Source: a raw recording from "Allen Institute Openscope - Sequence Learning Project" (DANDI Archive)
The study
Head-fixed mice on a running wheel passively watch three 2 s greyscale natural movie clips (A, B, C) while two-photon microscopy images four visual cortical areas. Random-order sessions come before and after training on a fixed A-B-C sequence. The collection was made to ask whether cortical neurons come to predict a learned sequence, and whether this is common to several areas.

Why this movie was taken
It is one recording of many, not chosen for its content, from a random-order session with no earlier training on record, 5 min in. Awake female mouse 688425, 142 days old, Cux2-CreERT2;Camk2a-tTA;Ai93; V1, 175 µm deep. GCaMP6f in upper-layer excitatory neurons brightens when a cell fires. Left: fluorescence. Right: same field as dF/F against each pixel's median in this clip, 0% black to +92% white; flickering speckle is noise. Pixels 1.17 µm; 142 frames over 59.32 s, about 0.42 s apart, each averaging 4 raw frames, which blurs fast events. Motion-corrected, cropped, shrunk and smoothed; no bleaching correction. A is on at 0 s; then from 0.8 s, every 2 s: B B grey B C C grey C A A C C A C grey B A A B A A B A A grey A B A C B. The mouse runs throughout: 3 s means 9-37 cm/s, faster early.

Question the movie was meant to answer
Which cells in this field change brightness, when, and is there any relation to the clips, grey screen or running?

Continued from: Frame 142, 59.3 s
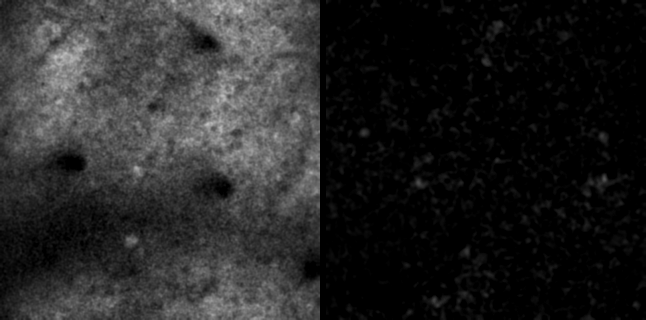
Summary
Layer 2/3 pyramidal neurons of V1 combine visual drive with local and feedback input. When they spike, calcium enters and GCaMP6f brightens, then fades within a second. Small groups of cells took turns while most stayed near their medians; isolated spikes may go unseen, since under half of single spikes were detected in this mouse line even close up (PMC8060029). Each clip had its own cells. In B, early cells such as a right-hand ring cell (1.7, 3.4, 7.6, 31.6 s) handed over to a top-edge cell 1.2-1.5 s into the clip (2.1, 4.2, 8.0, 32.0 s, weakly 38.3 and 44.2 s). In A, an upper-left cell fired 1.0-1.4 s in (18.1, 20.2, 26.1, 34.1, 36.2, 42.1, 48.0, 52.2, 56.0 s), with a top-left and a lower-left cell often joining late. In C, a cell just above the dark band fired in six of seven showings (11.4, 15.6, 21.5, 23.6, 27.3, 57.6 s). Neuropil rose mid-B and sank in every grey. One neuron in the dark band surged in three of four greys and outlasted them; another burst strongly, with a process, in the first and last grey.

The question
Largely yes for the clips. Many cells change brightness, and the timed activity pattern of one showing resembles other showings of the same clip (mean correlation 0.26 for A, 0.21 for B, 0.21 for C) but not of other clips (about 0); no shuffle of clip labels matched this. The upper-left A cell fired in nine of eleven full A showings and in none of the 18 others. B recruited most cells (about 15 a showing, against 12 for C, 9 for A, 6 for grey). Not every cell is exclusive: a right-hand C candidate also fired in A, and the cells that flared as B gave way to A at 32.8 and 45.0 s are different neurons. Grey is probably linked to the dark-band neuron (5.9, 13.5, 30.3 s), but it failed in the last grey and surged weakly at the start of an A (40.8 s). Running is unresolved: the mouse never stops, activity follows speed only weakly (correlation about 0.3 over 3 s bins), and speed falls steadily with time. Bleaching is small, because neuropil in the last grey is as bright as in the first.

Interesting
First, repeatable cells mark moments of all three clips with no training on record, so later sequence learning might reshape an existing map rather than build one. B's members also shift within the minute: a top-left cell serves only the first two showings, while an upper-left cell is strong only in the sixth and seventh. Confident of the clip-specific cells, unsure of the shift, which few showings support. Test: track the same cells over many showings and across training, with each clip reversed as a control.

Second, the dark-band neuron's seconds-long activity outlasts grey into the next clip. It could reflect slow release from clip-driven suppression, or an internal state, which its surge at 40.8 s without grey favours. At 0.0 s it was already bright and declining, so grey may have preceded that A; the stimulus log can show this. Moderate confidence. Test: average many grey periods of varied length, with running as a covariate.

Third, the burst neuron's detached-looking branch brightens at the start of two bursts 44 s apart and is gone within about a second while the soma stays saturated; when the soma re-fires at 10.1 s the branch does not. Two matched events favour one cell's dendrite over a neighbour's. Back-propagating spikes with faster dendritic clearance would fit, and such spikes can fail to raise calcium in particular branches of these cells (PMC8979587). Moderate confidence. Test: fast volumetric imaging of sparsely labelled cells.

